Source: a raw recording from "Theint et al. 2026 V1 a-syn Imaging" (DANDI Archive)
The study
The authors inject the primary visual cortex (V1) of Thy1-jRGECO1a mice with alpha-synuclein pre-formed fibrils, which seed aggregates like those in Lewy body dementias, or with a control solution, and image the awake mice through a cranial window over the following months.

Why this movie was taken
It is one of many recordings, collected to compare spontaneous and visually evoked activity; nobody chose it for what it shows, so it may be uneventful. The mouse is awake and head-fixed before a black screen, 4 months after injection; the file does not say which injection it got. Two-photon imaging of upper-layer V1; the red calcium indicator jRGECO1a brightens in neurons and their processes when they fire and does not report aggregates. Left: fluorescence. Right: rise above baseline (dF/F, each pixel's 30th percentile in this clip; black 0%, white +83%); faint flickering grain is photon noise. Excerpt of a 3000-frame recording: 150 frames, 0.4 s apart, 0 to 59.6 s, each averaging 4 raw frames taken at 10 Hz, so fast events are blurred. Pixels 1.1 µm. Frames are rigidly aligned; motion in depth remains and bleaching is uncorrected. No stimulus events.

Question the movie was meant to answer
Which neurons or processes brighten without visual stimulation, when, how often, and separately or together?

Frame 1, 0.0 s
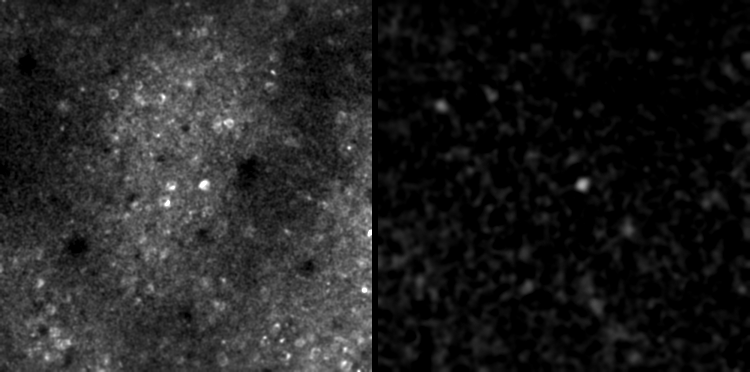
The upper-layer V1 network is mostly quiet here, with one neuron clearly active and a few others weakly raised. The Thy1 promoter drives jRGECO1a mainly in excitatory pyramidal neurons (PMC6181368). Some somata appear as small rings, because the indicator fills the cytoplasm and largely spares the nucleus, while the haze between them is neuropil, the mesh of dendrites and axons. The dark round gaps are probably blood vessels, which carry no indicator.

When a pyramidal neuron spikes, calcium enters through voltage-gated channels and jRGECO1a brightens within tens of milliseconds. It then fades quickly: in V1 of Thy1-jRGECO1a mice the half-decay was 110 to 180 ms (PMC6181368). A single 0.4 s frame can therefore hold most of a transient, and a signal lasting several frames implies repeated spiking. Even before a black screen, awake V1 stays active through recurrent, thalamic and arousal-related input. The recording asks which cells fire on that internal drive, and whether they fire together; alpha-synuclein aggregates could alter this, but this mouse's injection is unknown.

The compact soma near the central vessel is about 44% above its own baseline, probably from a recent burst, whereas its two bright neighbours show little rise. Their steady brightness therefore reflects indicator content or resting calcium more than current firing. A second cell farther off is also raised, with fainter patches elsewhere. The neuropil shows no general rise, which argues against a population-wide event now.

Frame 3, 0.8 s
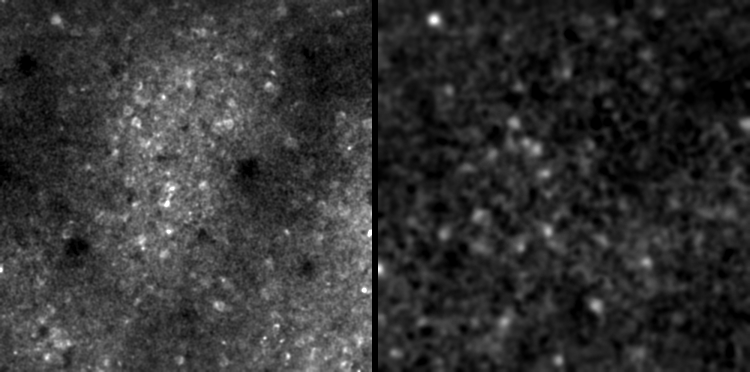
The network moves from sparse firing to broad co-activation. The compact soma near the central vessel loses about half of its signal by 0.4 s and no longer stands above its surroundings at 0.8 s, so its burst was short. The second raised cell instead brightens to about 40% at 0.4 s, then falls by 0.8 s.

By 0.8 s a different set of somata is raised: one strongly, in the far corner, and a loose group of weaker ones in the central patch. Another, below the patch, builds over all three frames. About 15 somata stand out from their immediate surroundings, up from two or three, and the average rise across the field, mostly neuropil, goes from about 2% to 11%. Neuropil pools the dendrites and axons of very many cells, so this simultaneous rise points to a shared input recruiting many neurons together, perhaps arousal-related, though nothing in the movie reports its source.

A shift of the brain in depth is a weaker explanation: the resting somata and small dark gaps keep their usual contrast at 0.8 s, and almost every local change is a gain rather than a loss. A slice through different cells would make some disappear as others appear.

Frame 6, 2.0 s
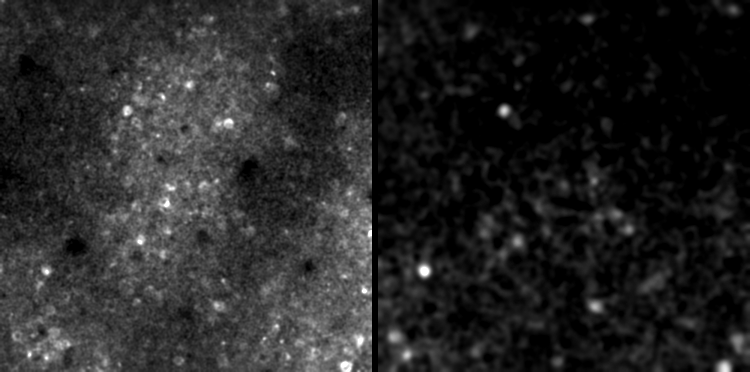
The broad activation of the network wanes over about a second, with individual pyramidal neurons peaking at different moments as it does. Two touching somata in the upper-left part of the central patch fire in sequence: the lower one peaks at 1.2 s, then its neighbour at 1.6 s as the first dims. Staggered peaks suggest separate bursts riding on the common activation. A third soma, lower in the patch, is strong at 1.2 and 1.6 s and back near baseline by 2.0 s.

Near the lower-left vessel, a soma appears abruptly at 1.6 s and stays strong at 2.0 s. Because jRGECO1a fades in a few tenths of a second, it must have kept spiking. More cells rise along the bottom edge. At 1.6 s about 16 somata still stand out locally, as many as at 0.8 s, although the neuropil has already begun to fall, first in the upper right.

The gradual riser below the patch nearly vanishes at 1.2 s and then returns, which fits two bursts. Part of the change at 1.6 to 2.0 s may be motion: resting somata lose up to a fifth of their usual contrast, as slight blur or defocus would cause. That cannot create the strong single-cell signals, but it makes weak ones here less certain.

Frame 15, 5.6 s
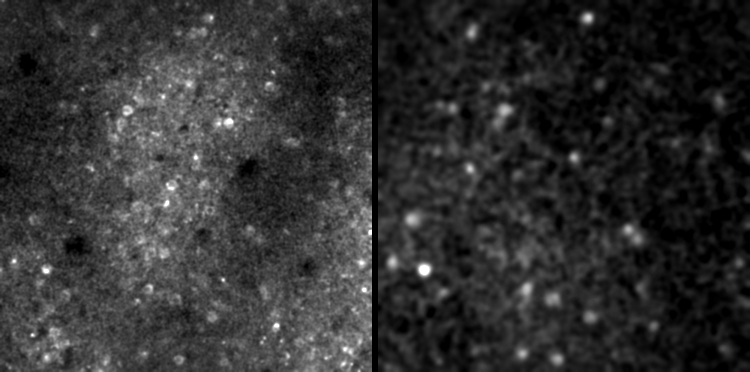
Individual pyramidal neurons fire in separate turns between two weak, broad rises of the network. The first rise spans 2.8 to 3.6 s, when the average signal over the field reaches about 9% and the far-corner soma fires again; the second arrives at 5.6 s. The soma near the lower-left vessel dims by 2.4 s and is low at 2.8 to 3.2 s, fires moderately at 3.6 to 4.0 s, and returns strongly at 5.6 s, so it bursts repeatedly. A soma toward the right edge is strong at 2.8 and 3.2 s and nearly gone by 3.6 s.

The clearest firing comes from two distant somata. One near the bottom is very strong from 3.6 to 4.4 s, fades at 4.8 s and stays weakly raised to 5.6 s. Another at the upper right of the central patch rises at 4.4 s, peaks at 4.8 s and is gone by 5.6 s. Signals this long need continued spiking, and the offset timing suggests separate bursts.

At 5.6 s many scattered somata rise with the neuropil, including the upper-left soma that fired at 1.6 s. Resting somata keep their contrast then, so a shared input explains this better than a focal shift.

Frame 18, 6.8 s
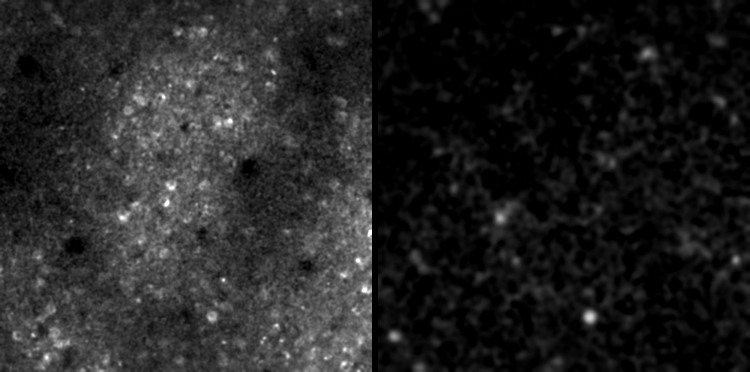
The broad rise subsides in steps and the network falls back to sparse firing by 6.8 s. Many of the scattered somata drop by 6.0 s, but the neuropil stays weakly raised through 6.4 s before it falls. The soma near the lower-left vessel stays strong to 6.0 s, then drops steeply by 6.4 s and further at 6.8 s, as expected once spiking stops and calcium is cleared. Another soma, between the central and lower-right vessels, outlasts 5.6 s too, peaking at 6.0 s and fading by 6.8 s, while one near the bottom edge peaks at 6.0 s. Their different durations show that cells recruited together stop at different times.

The soma below the patch, the same one that fired so strongly around 4.0 s, stays weakly raised at 5.6 and 6.0 s and strengthens through 6.4 and 6.8 s as its surroundings dim, consistent with continued spiking. Another soma, on the lower left side of the patch, rises at 6.8 s with fainter signal beside it. The resting somata and dark gaps look the same throughout, so these rises probably reflect firing rather than cells newly brought into focus.

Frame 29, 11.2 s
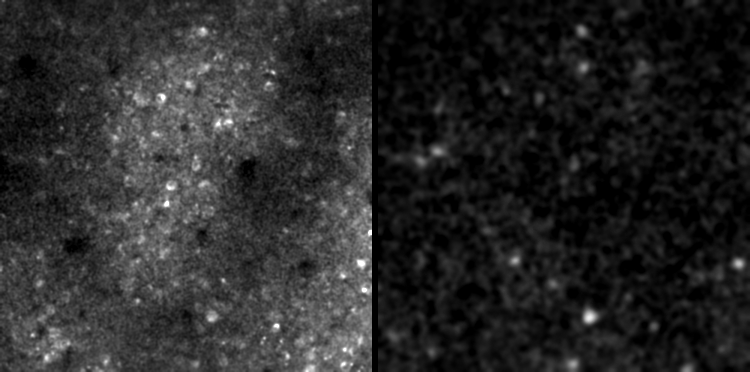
The network stays in sparse firing, with no general neuropil rise, but some cells keep returning for seconds. The soma below the patch nearly fades by 7.6 s, recovers by 8.8 to 9.2 s, dips again and is strong at 11.2 s. Its ring stays in place while this happens, so repeated bursts, with calcium cleared between them, are the likely cause.

Two somata beside the lower-left vessel are raised together at 7.6 s. One is gone by 8.4 s, while the other peaks at 8.0 s and declines through 9.6 s; that is slower than the indicator's own decay, so it probably kept spiking at a falling rate. At 8.0 s several distant cells briefly join, in the top-left corner, near the top edge and on the lower left side of the patch. A soma at the right edge strengthens by 9.6 s, peaks at 10.0 s and holds to 11.2 s, suggesting sustained spiking. Left of the patch, a soma that was already raised around 4.8 s is active again from 8.4 s, and a close neighbour joins clearly by 9.6 s; their partly independent dips suggest loose rather than locked activity.

A thin line ending at a bright spot appears only at 7.6 s, possibly an active dendrite or axon.

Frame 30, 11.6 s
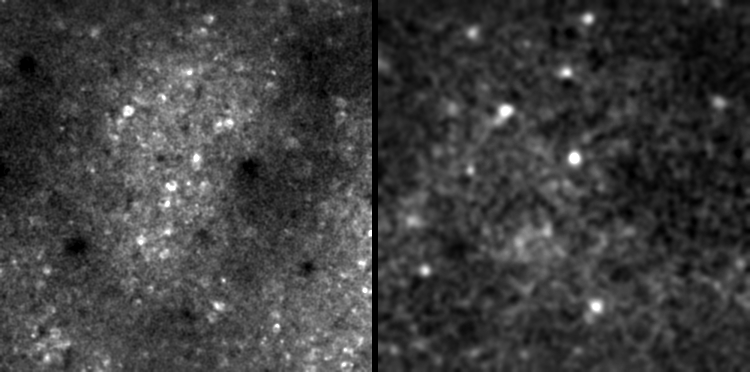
The network switches within one 0.4 s step from a few raised cells to its strongest joint activation so far. The average signal over the field rises from about 6% to 16%, and about 18 somata stand out from their surroundings. The strongest are a soma just left of the central vessel, one at the patch's upper-left margin with a short process, one below the patch and one high in the patch; neuropil and small somata low in the patch rise with them. Several of these, including the upper-left soma and those below the patch and near the lower-left vessel, were also active in the earlier broad rises, so a common input seems to engage some of the same neurons each time. Its source, perhaps arousal, is not reported here.

The somata left of the patch and at the right edge are less conspicuous against the raised neuropil but keep most of their signal. The vessels, dark gaps and resting somata also remain in place with little loss of contrast. A depth shift is therefore a poor explanation for the exchange.

Below the patch, the soma active at 11.2 s is still raised while its close neighbour fires more strongly, so two distinct cells are active there.

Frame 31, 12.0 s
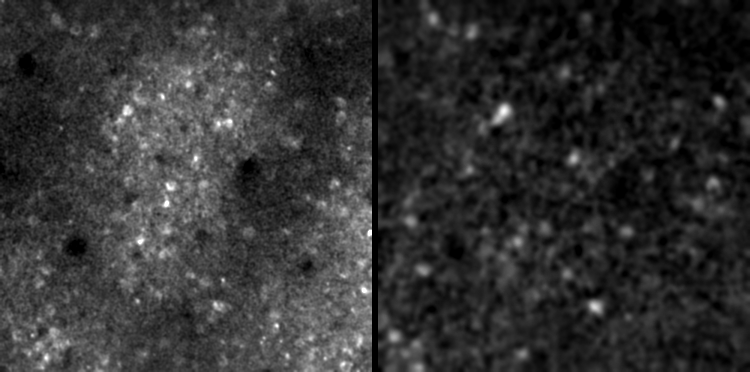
The joint activation subsides, though not completely. The average signal over the field falls by about a third in 0.4 s but stays well above its quiet level, and about 14 somata still stand out locally. The neuropil and small somata low in the patch lose much of their shared signal, so the common input was brief.

Cells drop out at different rates. The soma just left of the central vessel roughly halves, the one high in the patch more than halves, and one near the top edge almost disappears. The soma below the patch and the one at its upper-left margin remain the strongest, the latter with its short process still bright. jRGECO1a should lose most of its signal in 0.4 s once firing ends, so these two probably kept spiking after the others stopped.

New signals appear near the right edge, in the top-left corner and in somata at lower left. The plane looks unchanged, so these are probably other neurons beginning to fire as the first set falls silent; so late an onset suggests they follow the shared event rather than belong to its first volley.

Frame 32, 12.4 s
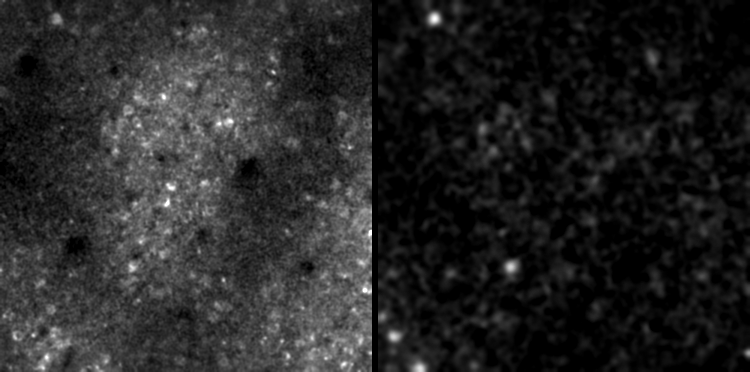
The network finishes leaving its joint activation: the neurons that outlasted it stop firing, and a small different set takes over. The two strongest cells at 12.0 s, at the patch's upper-left margin and below the patch, lose most of their signal in one step, as does the soma just left of the central vessel. With a half-decay of 110 to 180 ms in Thy1-jRGECO1a mice (PMC6181368), that is what an end of spiking would produce; the upper-left soma still shows as a faint ring in its place, so it has not left the plane.

A soma at the patch's lower-left margin, only weakly raised at 12.0 s, doubles to about 50%, while one in the top-left corner and two at lower left also strengthen against dim neuropil. All were already rising at 12.0 s, so these look like bursts that build over two or more frames. They lie far apart with little neuropil signal between them, which gives no sign of a new population event.

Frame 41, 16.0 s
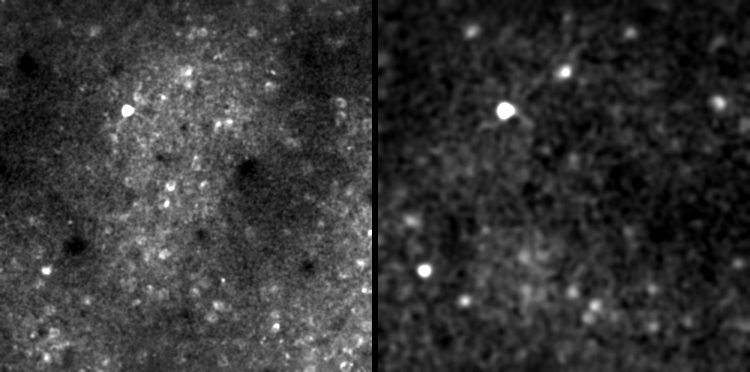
The network runs down to sparse firing and then, after a slow build-up, ignites again. The soma at the patch's lower-left margin stays raised through 13.2 s, weakens by 13.6 s and is gone by 14.4 s; a signal this long implies spiking for about a second. A soma near the top edge is weak at 12.8 s, very strong at 13.6 s and nearly gone at 14.4 s, a convincing separate burst. Single cells follow, below the patch at 14.8 s and at the left edge at 15.2 s, while the average field signal climbs from about 3% at 14.4 s to 8% at 15.6 s.

At 16.0 s it reaches 12% and about 15 somata stand out. The pyramidal neuron at the patch's upper-left margin, at baseline 0.4 s earlier, becomes the brightest cell in the field; it also fired at 1.6, 5.6 and 11.6 s. Thin processes beside it brighten weakly, probably dendrites in which back-propagating spikes open calcium channels. Somata below the lower-left vessel, high in the patch and near the right edge rise too, with neuropil low in the patch. Resting somata keep their contrast, so this is probably a shared input recruiting partly the same cells again.

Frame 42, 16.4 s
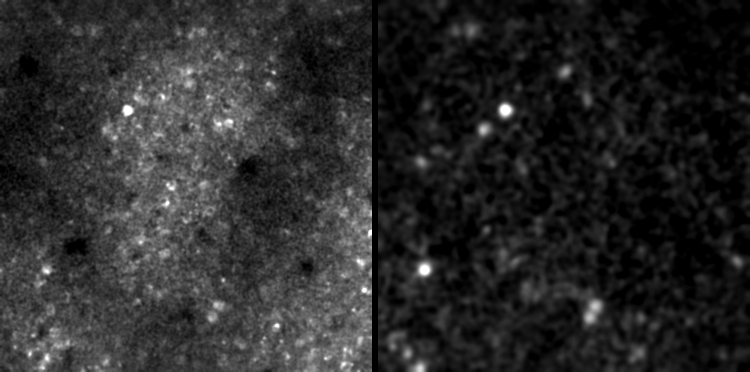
The joint activation subsides, and the network returns toward a few raised cells. The average field signal halves. The intensely active pyramidal neuron at the patch's upper-left margin stays the strongest but shrinks and dims, while the thin processes beside it drop to background. Since thin dendrites, with their high surface-to-volume ratio, generally clear calcium faster than somata, this could reflect clearance as firing slows. The soma below the lower-left vessel also stays strong, so both cells probably kept spiking.

The soma high in the patch roughly halves, the low-patch neuropil rise largely collapses, and the soma near the right edge returns close to baseline. These losses are within what jRGECO1a decay allows in 0.4 s, so any shared input was short and the recruited cells stopped at different times. A neighbour just below the strongest neuron and a soma at the bottom-left strengthen now and were not prominent at 16.0 s, so they join late. Two touching somata near the bottom stay raised together through both frames, possibly co-active.

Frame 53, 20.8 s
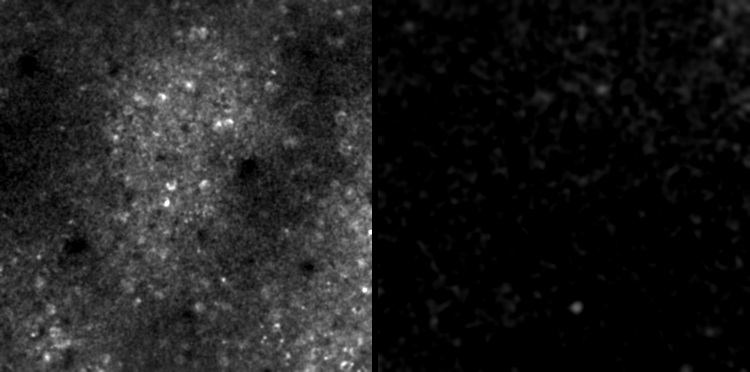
The network runs down again to very sparse firing, with single pyramidal neurons taking brief turns. The intensely active neuron at the patch's upper-left margin declines over three frames, to about 36% at 16.8 s and 19% at 17.2 s, and is near baseline by 17.6 s. This is slower than the indicator's own decay, so a thinning train of spikes probably followed the burst. The soma below the lower-left vessel stays moderately raised through 17.6 s and drops by 18.0 s, again suggesting continued spiking that then stops.

A neuron just beneath the lower-left vessel is raised only around 18.0 s; a left-edge soma is strong at 19.6 and 20.0 s. Beside the central vessel, a soma brightens at 19.2 s with an adjoining process, probably a dendrite, and a second spot next to it becomes strong at 19.6 s with faint thin processes extending on either side. A soma near the bottom peaks at 20.4 s. The faint neuropil rise at 20.0 s is much weaker than those at 11.6 or 16.0 s and involves few somata, so it is poor evidence of shared input; by 20.8 s only the soma near the bottom remains modestly raised.

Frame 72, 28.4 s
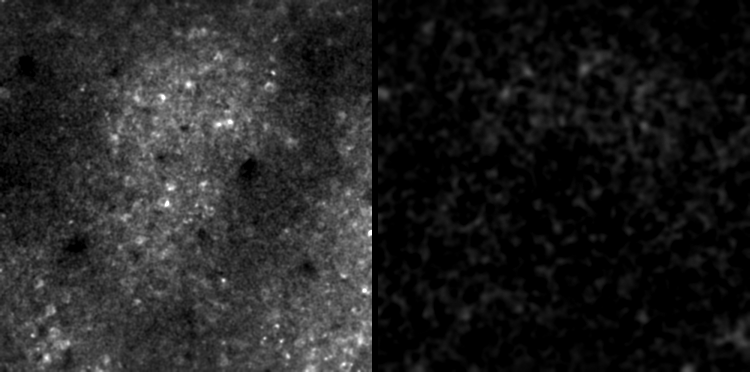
The network stays sparse, and one pyramidal neuron produces the strongest events of this stretch. A soma at the patch's lower-left margin, undetectable at 24.4 s, is brilliant at 24.8 s, lower at 25.2 s, up again at 26.0 s and gone by 26.4 s. It fires a second strong burst at 27.6 s, which is nearly over by 28.0 s. This cell lies about 30 µm from the one at the same margin that was active around 12.4 to 13.2 s, so it is a different neuron. Resting somata look the same throughout, and few surrounding cells join, so this is individual rather than population firing.

Just before, the compact soma near the central vessel fires alone at 24.0 s and is nearly back to baseline by 24.4 s. The soma near the bottom raised at 20.8 s is faint at 22.4 s, strong at 25.2 to 26.8 s with a peak at 25.6 s, and weak at 27.2 s; an adjacent soma rises with it at 25.2 to 25.6 s and separately at 23.6 and 27.6 s, so their coupling is loose.

A weak rise in the lower neuropil and several somata at 22.0 s fades by 23.2 s. By 28.4 s only faint activity remains, mainly in the upper patch.

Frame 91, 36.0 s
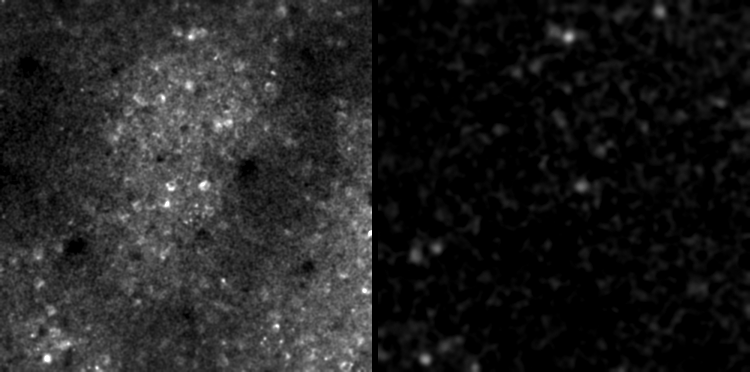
The network stays sparse, with individual neurons firing brief bursts between near-silent periods. The soma at the patch's lower-left margin is strong at 29.6 s, stays moderately raised through 31.2 s and is gone by 32.0 s, so a burst was probably followed by further spikes. It is probably the same cell that fired at 24.8 and 27.6 s.

At 30.4 s the compact soma near the central vessel fires with a process extending from it, probably a dendrite, and fainter linear signals appear elsewhere. At 30.8 s a soma higher in the patch and one near the top edge are also raised. These could be partly co-active, but they peak in different frames. Most drop to background by 32.0 s.

The main neuropil event follows: a broad rise, greatest toward the upper right, builds through 32.4 s, peaks at 32.8 s at about 7% on average, and fades by 33.6 s. Few somata stand out with it, so it may reflect axons or dendrites of cells lying outside this plane. At 34.4 to 34.8 s almost everything is quiet.

Activity then returns piecemeal: somata near the top edge rise at 35.2 s and again at 36.0 s, one at bottom left at 35.6 s, and the compact soma at 36.0 s. These onsets are staggered, so they do not look like a joint event.

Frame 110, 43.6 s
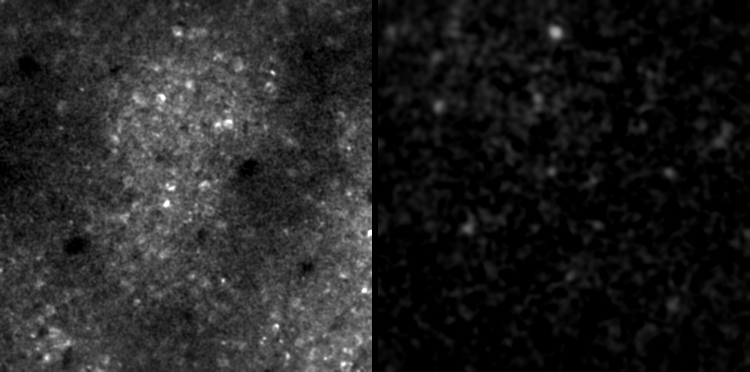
Individual pyramidal neurons continue taking brief turns, with little sign of joint firing. The compact soma near the central vessel falls to baseline at 36.4 s and is raised again at 37.2 s, then near baseline by 38.4 s, so it fires two short bursts rather than one long one.

Distant cells follow: weaker somata around the patch's lower-left margin at 38.0 to 38.8 s, a soma well below the lower-left vessel from 39.2 s with a peak at 40.0 s, then one at lower right at 41.2 and 41.6 s. One of the two steadily bright somata near the compact one also rises at 41.2 s, so its high resting signal does not prevent it firing. Neuropil is modestly raised at 40.8 to 41.6 s and dark by 42.0 s; resting somata keep their contrast, so this is probably a brief weak activation that recruits few somata.

The strongest event is a soma bordering the lower-left vessel, brilliant at 42.4 s and largely gone by 42.8 s, as fast indicator decay predicts. The top-edge soma now raised lies beside the one raised at 36.0 s, so it is probably a neighbour rather than a repeat burst.

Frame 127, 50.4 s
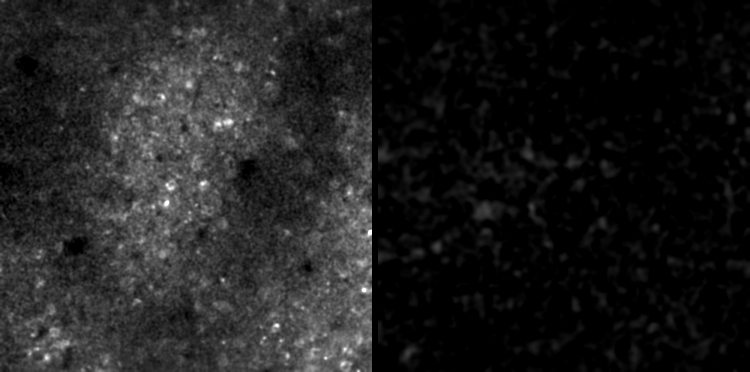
The network keeps firing in short individual turns, then falls nearly silent by 50.4 s, with only weak, diffuse neuropil signal left around the lower patch. At 46.0 s somata at the patch's upper right, near the central vessel and near the bottom are weakly raised. The bottom soma is raised again at 47.2 and 47.6 s, and a close neighbour then takes over, clearest at 48.4 s, so adjacent cells again take turns.

The strongest event is a soma at the patch's lower-left margin, at the same site as the bursts at 24.8, 27.6 and 29.6 s. It is brilliant at 47.2 s, still strong at 47.6 s and back near baseline at 48.0 s. jRGECO1a decays within a few tenths of a second, so a loss in one step simply marks the end of spiking. The resting somata and dark gaps are unchanged, which supports a real burst. A weaker soma at lower left is raised in the same two frames, and the lower neuropil rises modestly, so this cell was perhaps not entirely alone.

Near the top edge, one soma is raised at 44.4 to 44.8 s, then again at 48.0 s alongside a neighbour that persists to 48.4 s; both fade by 48.8 s, suggesting repeated, loosely shared firing.

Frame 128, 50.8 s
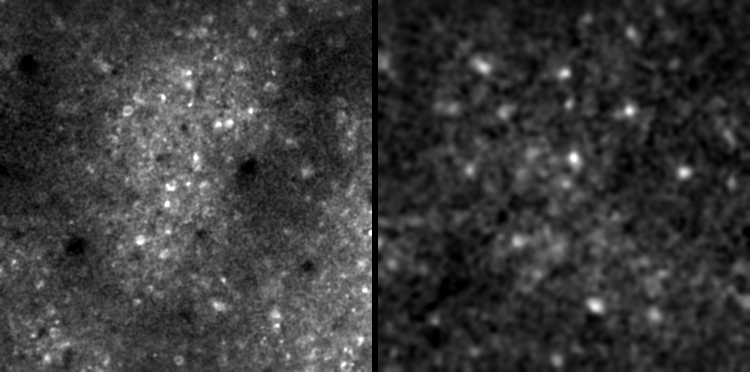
The network jumps within one 0.4 s step from near silence to its broadest rise in some time, with scattered somata and much of the neuropil going up together. The average field signal climbs from about 1% to 14%, and about 16 somata stand out from their surroundings. The strongest lie just left of the central vessel, to its right in the dim zone, beside the steadily bright pair, high in the patch, toward the upper left and below the patch. Those left of the vessel, high in the patch and below it were also among the cells raised at 11.6 s, so part of the same population is recruited again.

Near-simultaneous recruitment of distant pyramidal neurons and their processes points to a shared input. Arousal is one candidate, although in darkness most V1 excitatory neurons were unresponsive to locomotion in another study (PMC5030095), so running alone is not an obvious cause.

A focal shift is unlikely to explain much of this. Resting somata keep nearly their usual contrast, the vessels and dark gaps stay in place, and local changes are almost all gains. The small ring now visible at the patch's upper-left margin is a neuron already seen there, beginning to rise.

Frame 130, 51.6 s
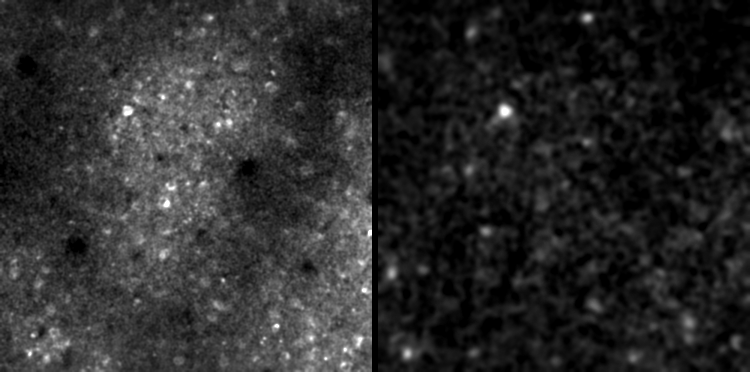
The joint activation first widens, then collapses to one intensely firing pyramidal neuron. At 51.2 s the average field signal is still about 14%, but some 25 somata now stand out locally, the most so far, as new cells low in the patch, at the right edge and at the left edge join those already active. Cells beside the bright pair and below the patch have dropped, so the recruited set changes within half a second, as it would if an input engages some cells early and others later.

The neuron at the patch's upper-left margin, a weakly raised ring at 50.8 s, fills in brilliantly at 51.2 s, along with a short process pointing down and away from it, probably a dendrite. Because its ring was already in focus, this is a burst. It is probably the same cell that fired at 1.6, 11.6 and 16.0 s, each time during a broad rise. By 51.6 s the soma is smaller but still strong, while the process has lost nearly half of its signal, consistent with faster dendritic clearance.

Neuropil falls by half at 51.6 s. The somata on either side of the central vessel outlast the first step but fade by then. Somata near the top edge and bottom-left corner stand out at 51.6 s.

